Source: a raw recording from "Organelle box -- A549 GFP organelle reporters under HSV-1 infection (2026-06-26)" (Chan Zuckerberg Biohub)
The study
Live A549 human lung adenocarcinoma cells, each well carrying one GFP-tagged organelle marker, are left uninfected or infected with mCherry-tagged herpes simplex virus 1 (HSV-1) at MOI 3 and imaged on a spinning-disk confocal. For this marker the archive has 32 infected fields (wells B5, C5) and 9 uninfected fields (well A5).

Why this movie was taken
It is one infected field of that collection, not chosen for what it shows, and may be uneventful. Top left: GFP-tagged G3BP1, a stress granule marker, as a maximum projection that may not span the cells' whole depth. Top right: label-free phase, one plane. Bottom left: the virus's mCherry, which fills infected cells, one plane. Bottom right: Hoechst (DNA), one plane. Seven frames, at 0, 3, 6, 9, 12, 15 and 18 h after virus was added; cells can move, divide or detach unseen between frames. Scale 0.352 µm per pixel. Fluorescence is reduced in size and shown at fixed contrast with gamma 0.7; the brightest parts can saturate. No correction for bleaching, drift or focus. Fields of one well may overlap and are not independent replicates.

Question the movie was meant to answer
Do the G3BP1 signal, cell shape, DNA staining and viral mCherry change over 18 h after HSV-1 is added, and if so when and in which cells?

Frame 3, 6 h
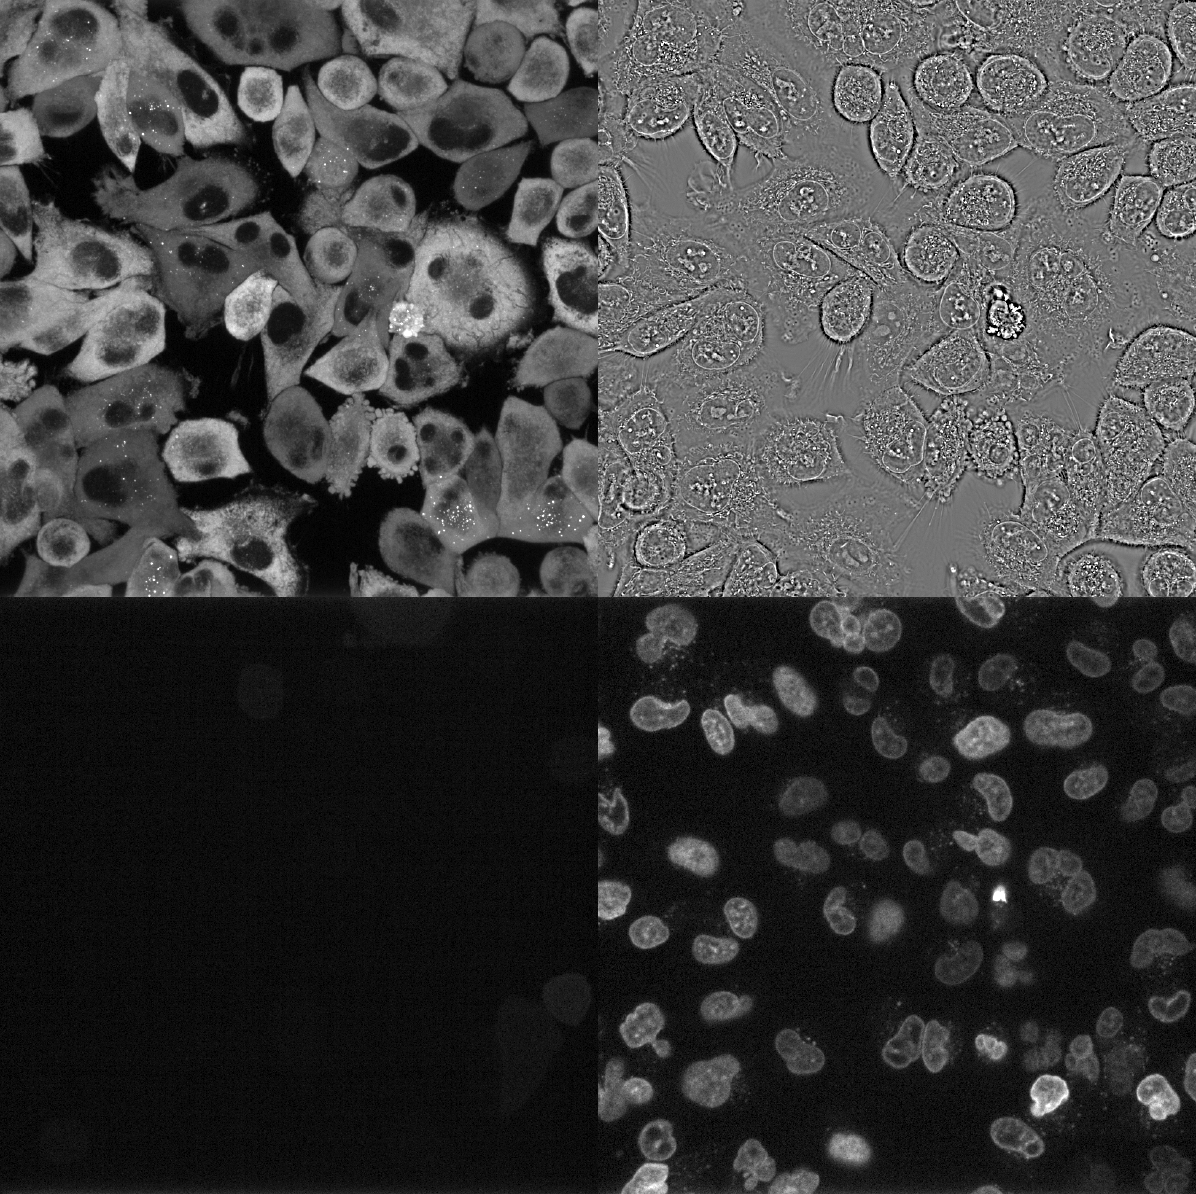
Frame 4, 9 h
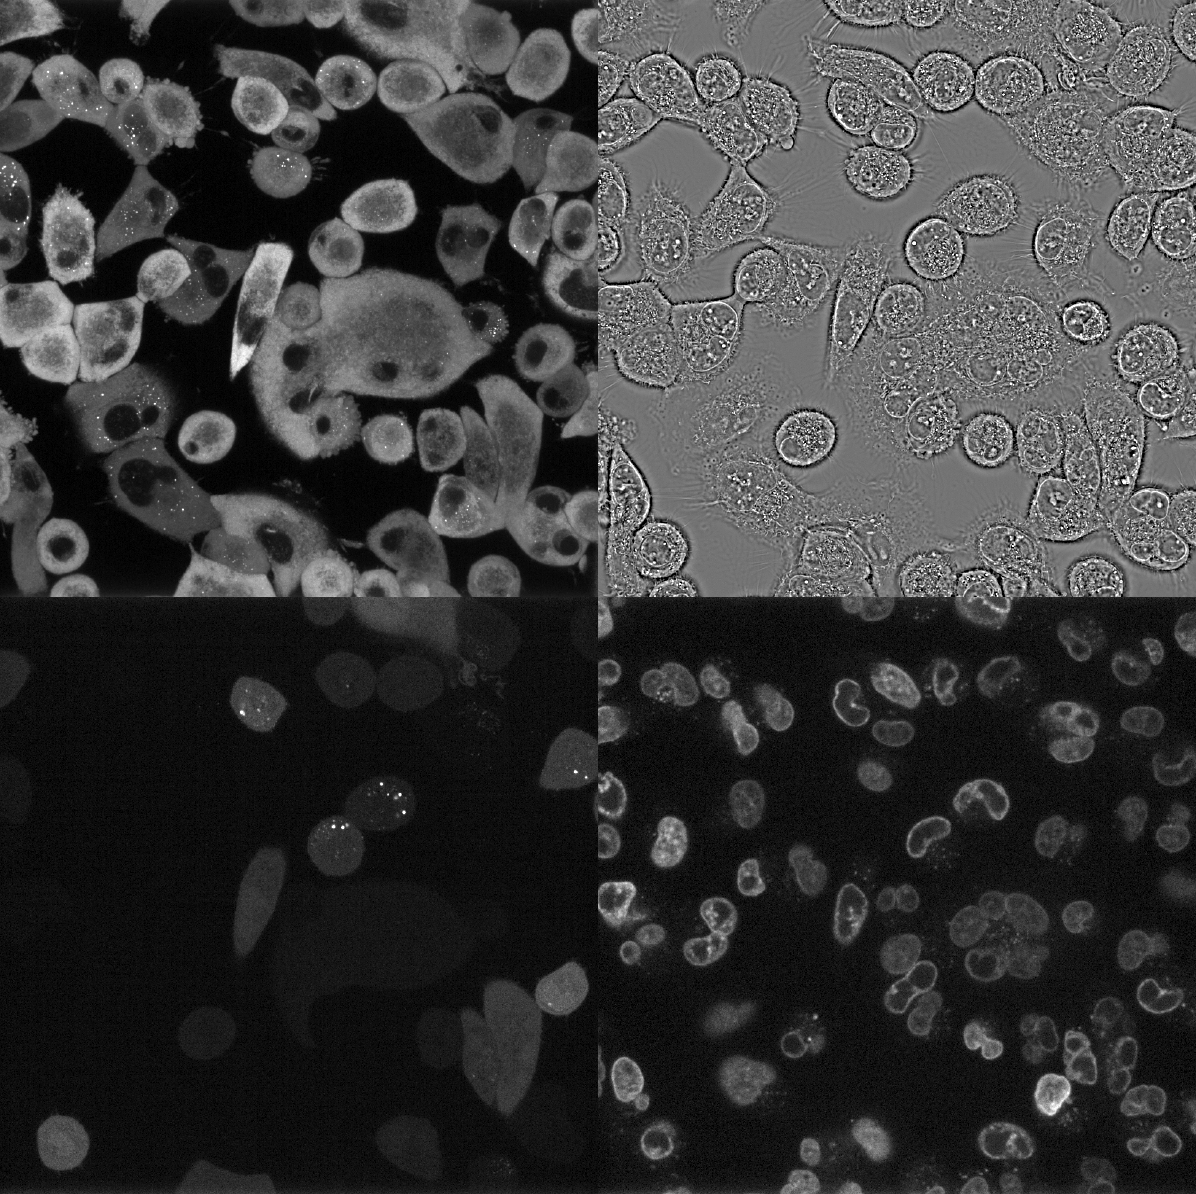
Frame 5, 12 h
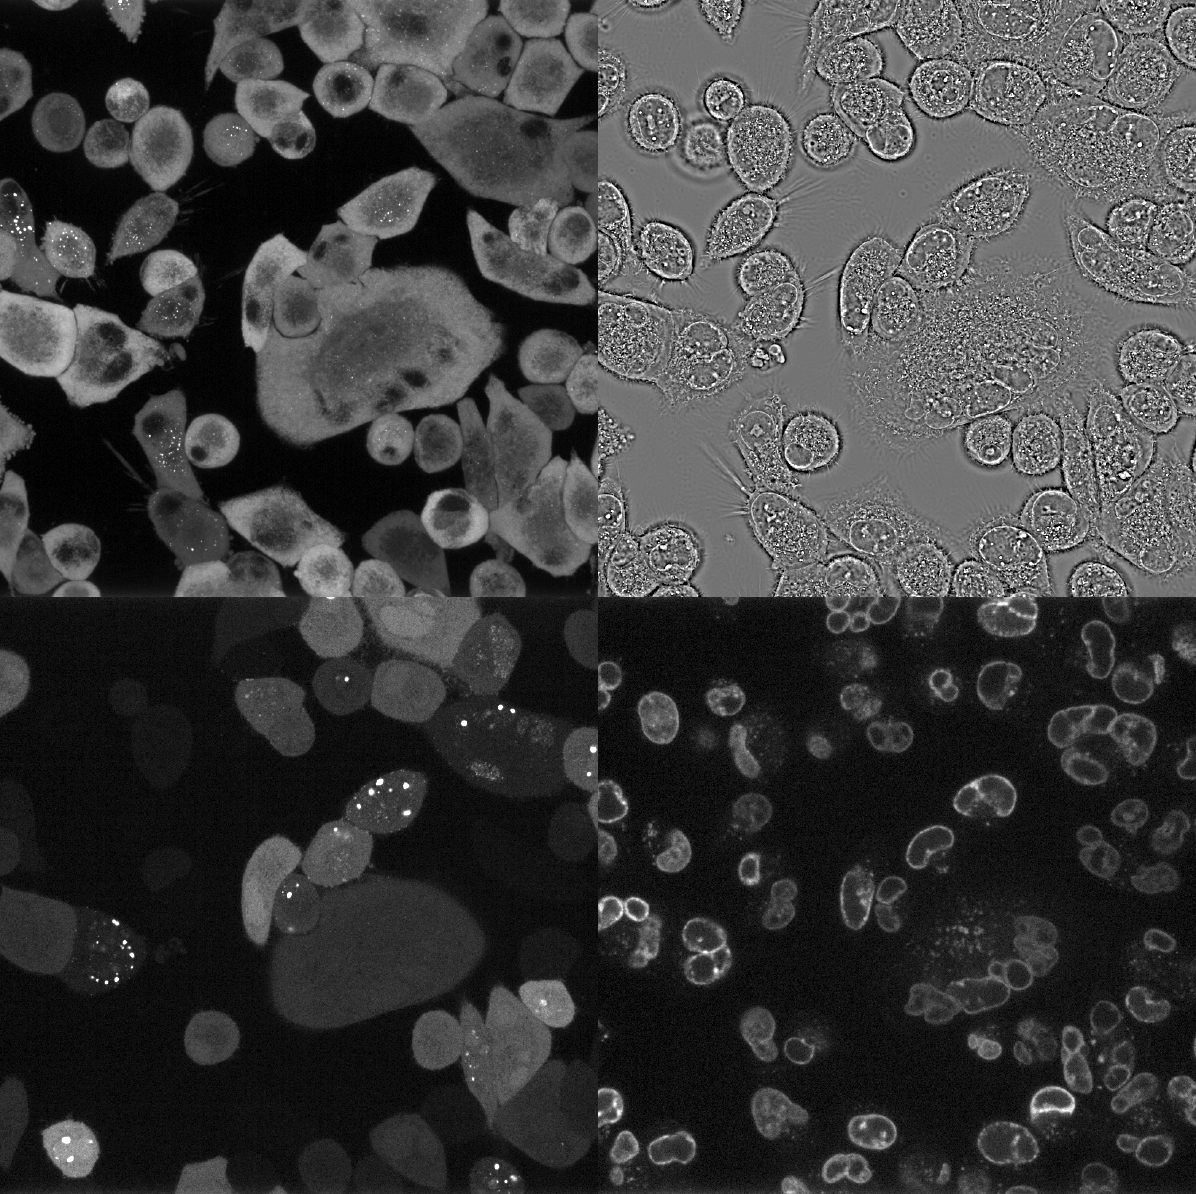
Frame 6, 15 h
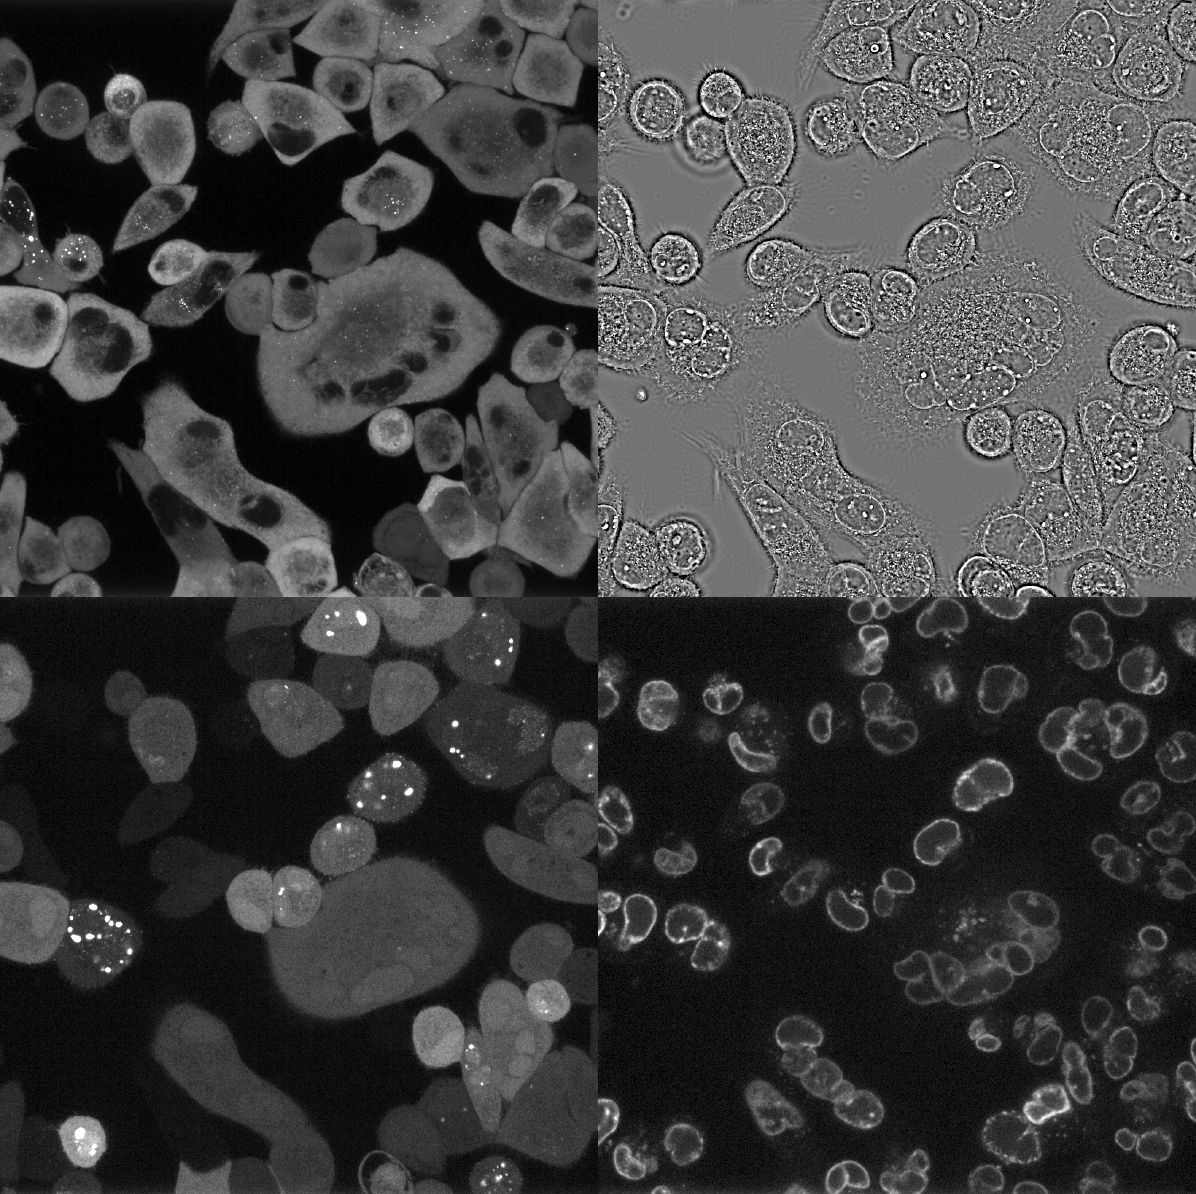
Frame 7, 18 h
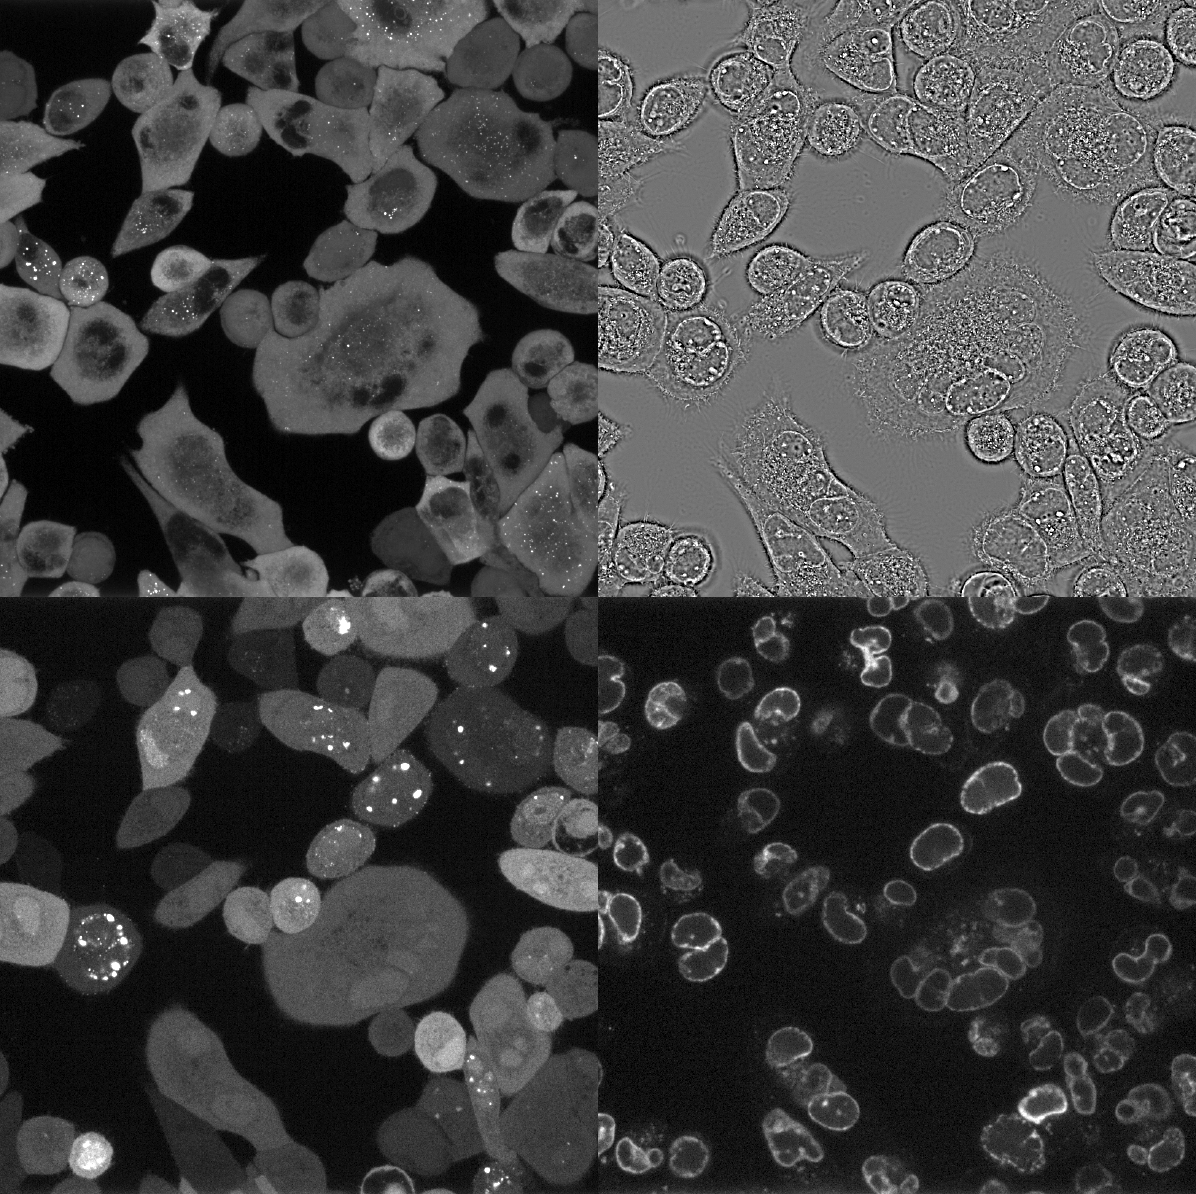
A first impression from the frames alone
Infected cells fall into foci-forming and diffuse mCherry types. The frames show cells with very bright nuclear mCherry foci over a modest diffuse signal, most clearly at 9-12 h, while other cells carry as much or more diffuse mCherry with no foci. Foci therefore do not simply follow total reporter level. Possible causes (inference) are a different stage of replication, a nuclear assembly or aggregation step entered by only some cells, or a mixed virus stock in which some genomes carry the reporter as a fusion and others as free mCherry. A single confocal plane could miss foci in some cells, but the large flat syncytium shows none at several times.

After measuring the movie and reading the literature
Viral red protein: bright dots or even glow
In four filmed fields of herpes-infected lung cells, about 40% of nuclei with clear viral red signal (72 of 185 at 18 h) held bright red dots, while the others were evenly red and often just as bright; the cause is unknown.

The tests that would settle the cause (virus construct, stock sequence or plaque purification, capsid staining, z-stacks) could not be run. What follows is what is seen in four infected fields from two wells.

The viral mCherry shows two arrangements: intensely bright dots, and a smooth fill of the whole cell. At 18 h, 72 of 185 clearly mCherry-positive nuclei had dots; at 9, 12 and 15 h it was 17/43, 48/115 and 65/150. All four infected movies show both; the uninfected one opened shows neither.

The dots are real. At 9 h, 81-97% lie over Hoechst-defined nuclei, more than nearby random points; by 18 h many lie outside. Of 595 large nuclear foci, 70% sit on a refractile body in the label-free image against 30% of matched points. mCherry is a single plane, so no projection or averaging created them, though it can hide them.

Dots only weakly follow reporter brightness (rho 0.11-0.18): 19 of the 40 brightest nuclei at 18 h lack them. A modest link remains (39/83 bright v 33/102 dimmer, p=0.049). So the reader's main point, that foci do not simply track total mCherry, holds.

The stronger idea of two fixed types does not hold cleanly. Of 34 nuclei followed from 9 to 18 h, 10 always had foci after 9 h as well as at 9 h, 13 never did and 11 changed. Foci were commoner three hours after first detection (25/49) than at first detection (29/112), so stage contributes and the flat overall fraction partly reflects newly positive cells. Two cells that start with foci and very little fill gain some fill later. DNA margination did not differ between the classes, which argues against stage as the whole story. Multinucleate bodies elsewhere carry many foci, so fusion is not the divider.

My best guess, by inference and only about 40% likely, is two forms of mCherry, one capsid-like and one soluble. A single fusion that aggregates in some cells (30%) and infection stage (20%) are serious rivals.

The nearest known work opened is PMC3432071, where HSV-1 with fluorescent VP26 gives grainy nuclei and bright nuclear aggregates in a cell- and time-dependent fraction of cells. Reversion of such viruses to non-fluorescent forms has been reported (PMC5977239). What remains is the live co-occurrence of dotted and smooth cells in this dataset. It is best taken as a caution: mCherry brightness or texture here is not a simple measure of infection.

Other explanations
(1) One virus with one capsid-type fusion that aggregates in some cells and stays soluble in others: about 30%. For: published XFP-VP26 aggregates in a fraction of cells, depending on cell type and time. Against: published non-aggregated nuclei are grainy, not smoothly filled.

(2) Infection stage: about 20%, and it surely contributes. For: foci 29/112 at first detection v 25/49 three hours later; grains grow into bodies. Against: 13/34 tracked nuclei stay without foci; some have foci at first detection; DNA rim/centre ratio does not differ between classes (p=0.29, 0.54, 0.47 at 12, 15, 18 h; at 9 h 1.73 v 1.39, p=0.15, only 6 v 13 nuclei).

(3) Single plane missing foci: about 5% as the whole cause, some undercount certain; also masking of foci by bright fill. Against: absence repeats over frames.

(4) Lysosomal mCherry or debris: about 5%; could explain late cytoplasmic dots.

Rejected: detector, bleed-through or display origin of the dots (absent in control; no GFP rise; phase bodies coincide). Rejected: syncytia lack foci as a rule (multinucleate bodies in other2 and other4 have many).

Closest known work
PMC3432071 (opened in passages), nearest: HSV-1 with fluorescent VP26. Same: some infected nuclei grainy, others with bright aggregates, varying with tag, cell type and time (25% of nuclei at 6 h, 70% at 10 h for a GFP-VP26 strain). Differs: known fusion, mainly Vero cells, fixed; no smoothly cell-filling class reported in passages read. Left as new: only the side-by-side, live co-occurrence with smooth cells in A549, of unknown cause. Captions of its Figures 3, 4 and 6 suggest the closest look (not viewable).

PMC5977239 (opened in passages): says earlier fluorescent VP26 viruses aggregated and some reverted to non-fluorescent virus; occasional whole rounded cells lacked a distinct pattern. Differs: HSV-2 mNeonGreen, stable, no aggregates; reversion gives dark, not diffuse red, cells.

PMC12716837 (opened in passages): eYFP-VP26/gM-mCherry HSV-1; infected cells progress at different rates. No foci-versus-diffuse split in passages read.

PMC5977213 (opened in passages): CFP/YFP recombination assay; a lead only.

PMC2913958 (abstract only): VP26 mutant virus with nuclear capsid aggregation. PMC2346754 (de Oliveira 2008): not in the open collection.

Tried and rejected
Tests against or not helping: (a) time since first detection showed foci rising, weakening the argument from the flat fraction. (b) My first reading of 26 linked nuclei (11 never with foci) included uninfected-looking ones; with positives only at the same linking it is 2 of 13, and 13 of 34 with looser linking. (c) Rim phase-body score did not differ between foci, diffuse and mCherry-negative nuclei (p=0.36-0.72): not informative. (d) GFP puncta showed no difference. (e) Foci nuclei were larger at 18 h (1640 v 1443 px, p=0.005) with higher nuclear/cytoplasmic mCherry at 12 and 18 h, inflated by foci themselves. (f) Diffuse level was higher in foci nuclei at 12 h (172 v 118, p=0.014). (g) In other2 three nuclei of one region already had foci at 6 h; no nucleus at 0-3 h passed the cut (one 1-px hit at 0 h).

Limits: tests uncorrected; nuclei of one multinucleate cell not independent; faint grains and foci under bright fill are missed; linking favours still cells, and the looser linking risks mismatches. mCherry is one plane, so projection or averaging cannot make foci; excerpting, size reduction, gamma and saturation distort intensities; out-of-plane foci are missed.

